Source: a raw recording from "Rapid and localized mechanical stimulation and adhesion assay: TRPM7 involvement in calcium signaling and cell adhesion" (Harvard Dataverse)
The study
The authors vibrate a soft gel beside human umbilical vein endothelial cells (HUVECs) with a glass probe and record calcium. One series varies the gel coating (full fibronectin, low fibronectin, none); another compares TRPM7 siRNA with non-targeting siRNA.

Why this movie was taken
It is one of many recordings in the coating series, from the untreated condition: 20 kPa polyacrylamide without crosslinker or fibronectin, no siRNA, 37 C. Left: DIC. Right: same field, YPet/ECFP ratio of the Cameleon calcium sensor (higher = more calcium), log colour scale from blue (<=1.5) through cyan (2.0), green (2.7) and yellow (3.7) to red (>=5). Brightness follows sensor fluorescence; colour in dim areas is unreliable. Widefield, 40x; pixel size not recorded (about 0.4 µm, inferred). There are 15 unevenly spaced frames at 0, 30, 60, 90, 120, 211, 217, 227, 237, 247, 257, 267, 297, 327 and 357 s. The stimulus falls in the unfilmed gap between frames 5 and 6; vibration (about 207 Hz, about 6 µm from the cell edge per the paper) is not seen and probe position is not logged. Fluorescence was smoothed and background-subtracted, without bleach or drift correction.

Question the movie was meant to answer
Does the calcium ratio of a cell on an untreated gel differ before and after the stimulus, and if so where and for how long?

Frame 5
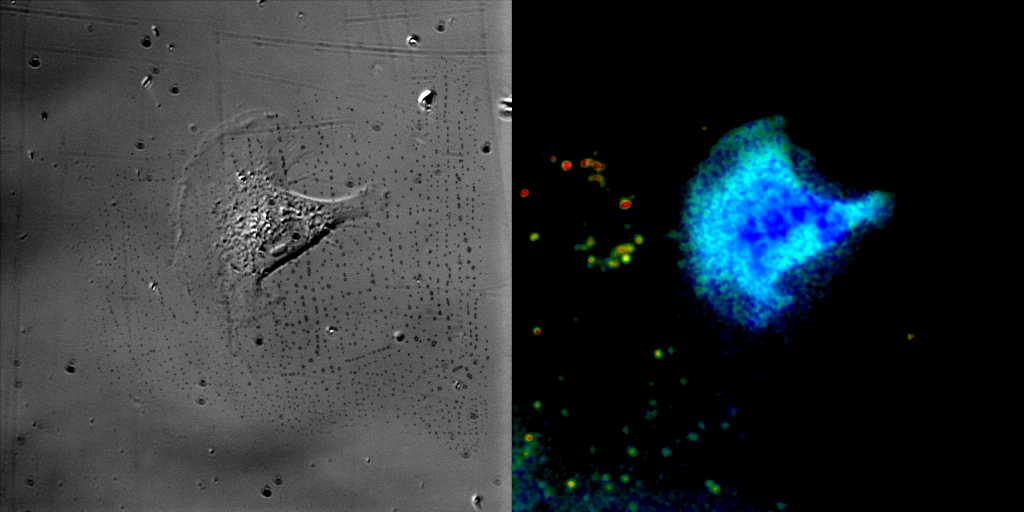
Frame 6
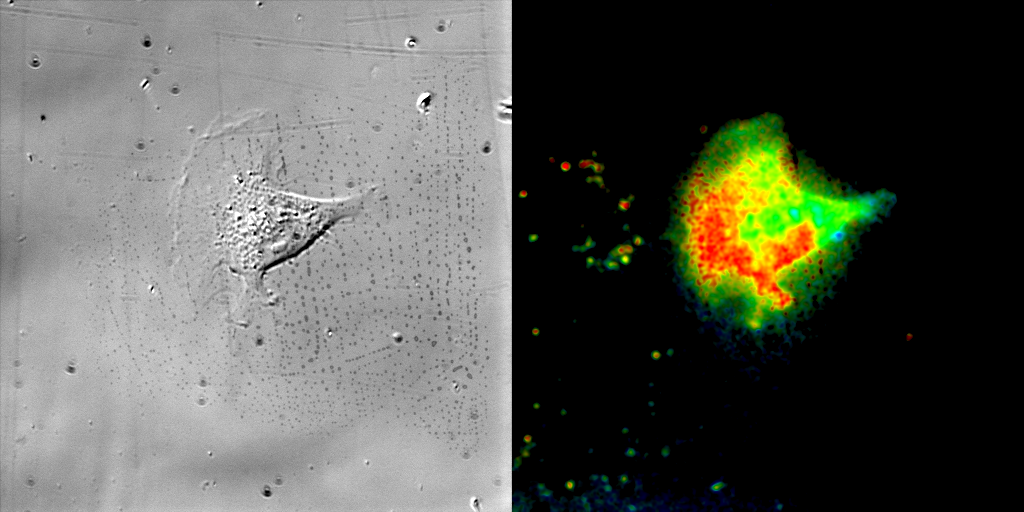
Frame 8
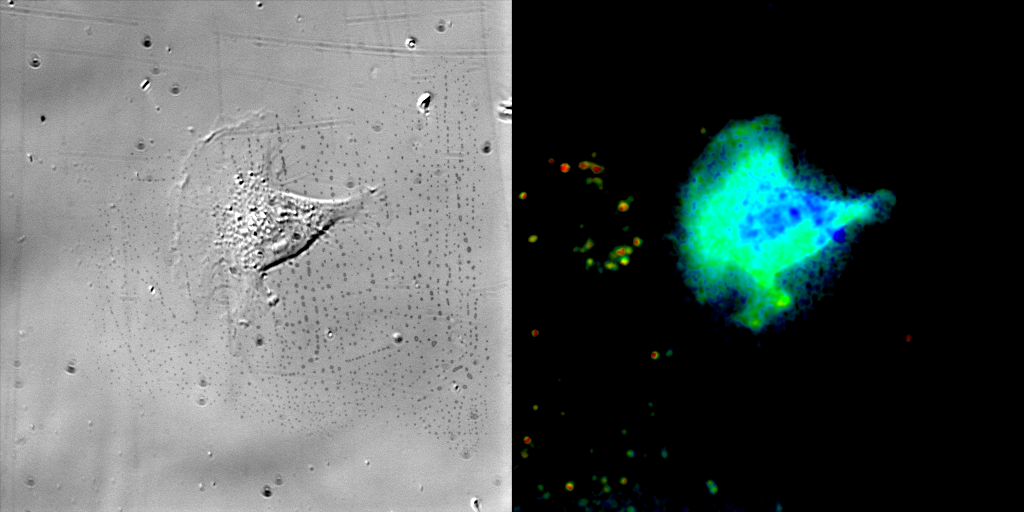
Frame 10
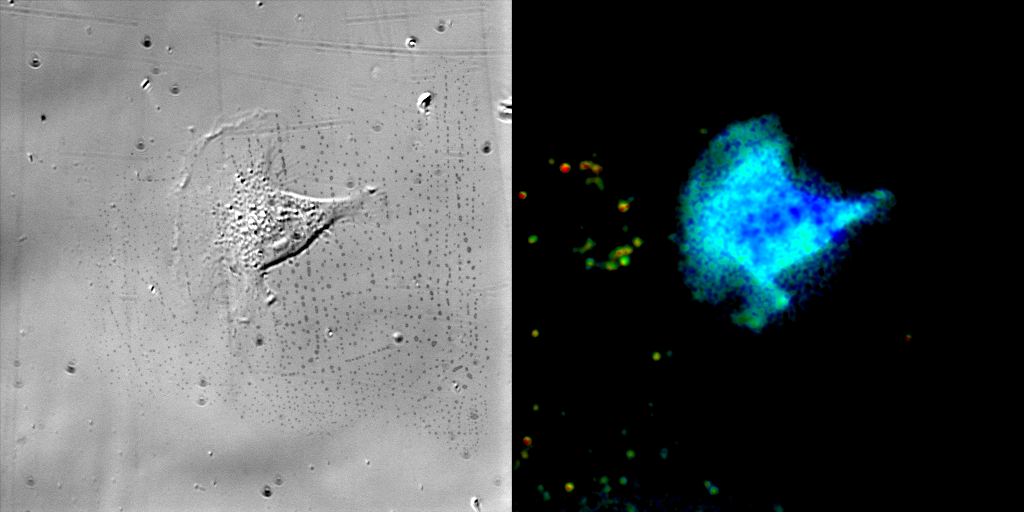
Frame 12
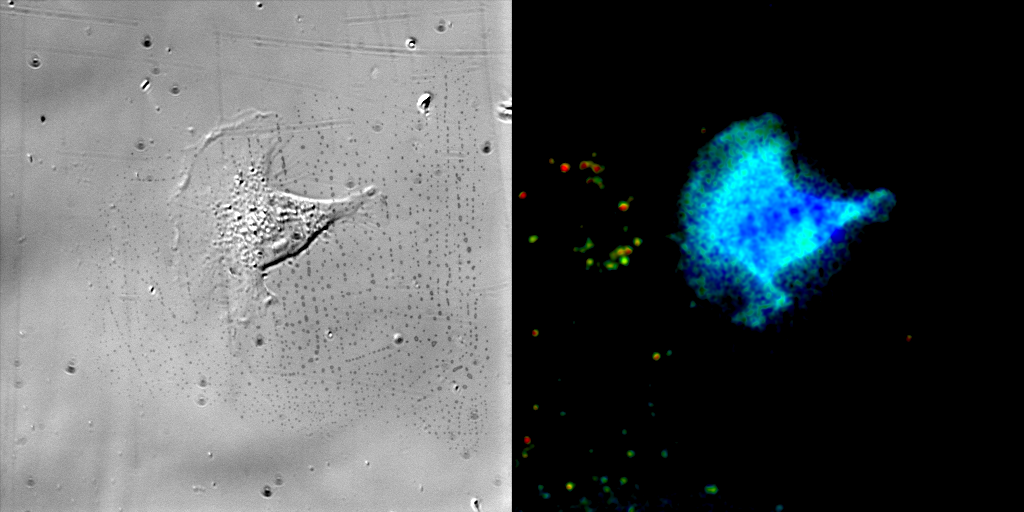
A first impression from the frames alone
Calcium rises last and clears first at the process tip, but rises early and clears last on the lower side. Seen: in frame 6 the lower body is already near its maximum while the process tip is still about 2-2.5. In frame 7 the tip reaches about 4.4. By frame 8 the tip is near or below the body, while the lower corner stays at 2.4-2.6, and in frame 9 the dim lower-left lamella also still reads above the body. The tip's pulse is therefore brief (bracketed by 211 and 227 s), and the lower side's is longer at both ends. The notes treat arrival and clearance separately. Inference: a uniform regenerative wave would give similar pulses everywhere, merely delayed. A duration gradient suggests prolonged entry or release near the disturbed side, or faster extrusion in the narrow process with its high surface-to-volume ratio. Both regions are thin, so geometry alone does not easily explain opposite durations. The dim sensor signal in both places limits confidence.

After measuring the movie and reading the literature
One cell: calcium lingered where it rose early
In one endothelial cell whose gel was briefly shaken, calcium was already high on the lower side when filming resumed yet lingered there for tens of seconds, while the far tip rose last and was back to normal within about ten seconds of its peak.

The broader claim fails first: of two other movies where it could be tested, neither shows early-rising regions clearing more slowly (rho -0.08 and -0.31), and only one keeps a long tail at its hot side. What follows is shown in one cell.

Shaking the gel beside this endothelial cell raised calcium throughout it. When filming resumed at 211 s the lower body was near its maximum while the process tip had made 17% of its eventual rise. Six seconds later the tip and the top lobe were among the highest regions. Ten seconds after that the tip had 1% left, the top lobe 7%, the body 13% and the lower corner 33-48%; part of the corner still held about 20% at 257 s.

In 92% of corner-tip block pairs and 82% of corner-top-lobe pairs, the corner was lower at 217 s and higher at 227 s. Across 214 blocks, early rise went with slow clearance (rho 0.74), within each brightness band, without the corner itself, and without a shared denominator. The start of the lower-side pulse was not filmed, so its full width is unknown; and the tip is not special, since the top lobe behaves alike.

A wave that merely arrives late would also leave late. Here the last to rise empties first from a higher observed ratio, an order that no calibration common to the cell can reverse. Transmitted light shows the flat corner margin replaced by bleb-like knobs across the stimulus; these fade by about 300 s, alongside the corner's calcium. I infer, without a logged position, that the probe stood there and the disturbed edge kept admitting or releasing calcium. A second cell offers a control: before stimulation its later hot spot emptied within 30 s of a spontaneous rise, but after the stimulus a similar observed rise kept nearly half for 34 s.

Mechanism is untested. Thin geometry, an earlier unfilmed load, or haze in the dim corner remain possible; smoothing and clipping do not produce the pattern. One untreated cell's hot spot clears promptly, which speaks against a general rule.

The source paper records only the maximum in one region near the probe. The nearest paper I opened, PMC3203865 by the same group, showed near, middle and far traces and that global responses need entry and then store release. What is left as new is the clearance comparison, a modest extension from one clear cell.

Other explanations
1. Faster extrusion or uptake in thin, high surface-to-volume far regions (about 20%). For: process and top lobe are thin and clear fastest. Against: the corner and lower-left lamella also look thin and clear slowest; the gradient holds within each brightness band, brightness being only a rough thickness proxy; the FN-D1-C1 spontaneous rise cleared promptly at the later slow site. Thickness was not measured.

2. Larger, partly unfilmed calcium load near the probe with ordinary clearance (about 15%). For: the corner could have peaked before 211 s, loading buffers and stores; haze could dilute its ratio. Against: its ratio was already below the far regions at 217 s and crossed above them by 227 s, also in the bright neck against the bright shaft. FN-D1-C1's true post-stimulus peak may also have been higher than filmed.

3. Background, focus, movement or bleaching artefact as the main cause (about 10%). For: dim corner tip, thickening knobs, lower-left dimming, pre-stimulus drift at the tip (-0.07 ln). Against: brightness-matched edges elsewhere keep a third or less of the corner's log residue (but up to 70% of the lower-left's), bright neck and shaft agree, and the gradient remains without the corner.

4. Uniform wave merely delayed: rejected; the first to rise would be the first to fall.

5. Slow sensor release: cannot by itself make a spatial difference, and the tip falls fully within 10 s.

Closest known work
Nearest: PMC3203865 (opened), the same group's earlier HUVEC gel-vibration study. Same: Cameleon HUVECs, probe beside the cell, near/middle/far time courses (Fig 2A), global responses (80% of samples) needing stretch-channel entry and then PLC/IP3/store release. Different: fibronectin gels; cells classified by far-to-near amplitude; no comparison of regional clearance in the parts read. Its near/middle/far traces could already contain this pattern; the figure could not be viewed. Left as new: only the comparison of clearance with arrival inside one whole-cell response.

PMC7895973 (opened): laser-wounded MCF7 cells; calcium accumulates near the wound, the hole closes in about 5-7 s, removal takes 8-10 times longer. Same: lasting calcium near an injury. Different: a true wound, a different cell, no far process with a short pulse.

PMC4168753 (opened): osteoblast AFM indentation; deformation gives local calcium whose duration follows contact time, micro-injury gives a global transient; both blocked by Gd3+ or calcium-free medium. Different: no spatial gradient of decay within a global response in the parts read.

PMC7817837 (abstract only): STIM-Orai1 raises calcium in expanding blebs. PMC2668752 (abstract only): PMCA clearance in olfactory cilia, a lead for the thin-process rival.

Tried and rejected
Measurements against my reading: arrival-clearance coupling is absent or reversed in the two other testable movies, over blocks within 100 px of the hot spot (rho -0.08 FN-D1-C1, -0.31 NOTREAT-D1-C2). NOTREAT-D1-C2 at 12 s keeps 0.24 of its rise within 30 px of the hot spot and 0.46 at 60-100 px, with small noisy far amplitudes. Half-fall times are not resolved. The tip's ratio drifted down before the stimulus (-0.07 ln). The upper-left rim, far from the corner, keeps ln +0.10, +0.07, +0.05 at 227-247 s, so the gradient is not perfectly smooth and the lower-left residue (+0.15, +0.12, +0.04) is only modestly larger.

Rejected: dim signal as the full cause; confinement to the blebbing corner; higher observed peak at the corner; tip-specific behaviour; spurious correlation from shared denominators; dependence on one assumed calibration (12 tried).

Could processing or excerpting have made it? Smoothing (sigma 1.5 px) is far too local for a gradient over about 150 px. Colour clipping touches 23-24% of tip and top-lobe pixels at 217 s and hides, rather than creates, their height. Per-frame background subtraction cannot by itself make different residues at equal brightness, but local haze could bias the dim corner tip. Widefield averaging through depth mixes cytosol, stores and haze. YPet and ECFP are separate images, so movement of the knobs could bias their ratio. The 91 s gap hides onset and any earlier peak.

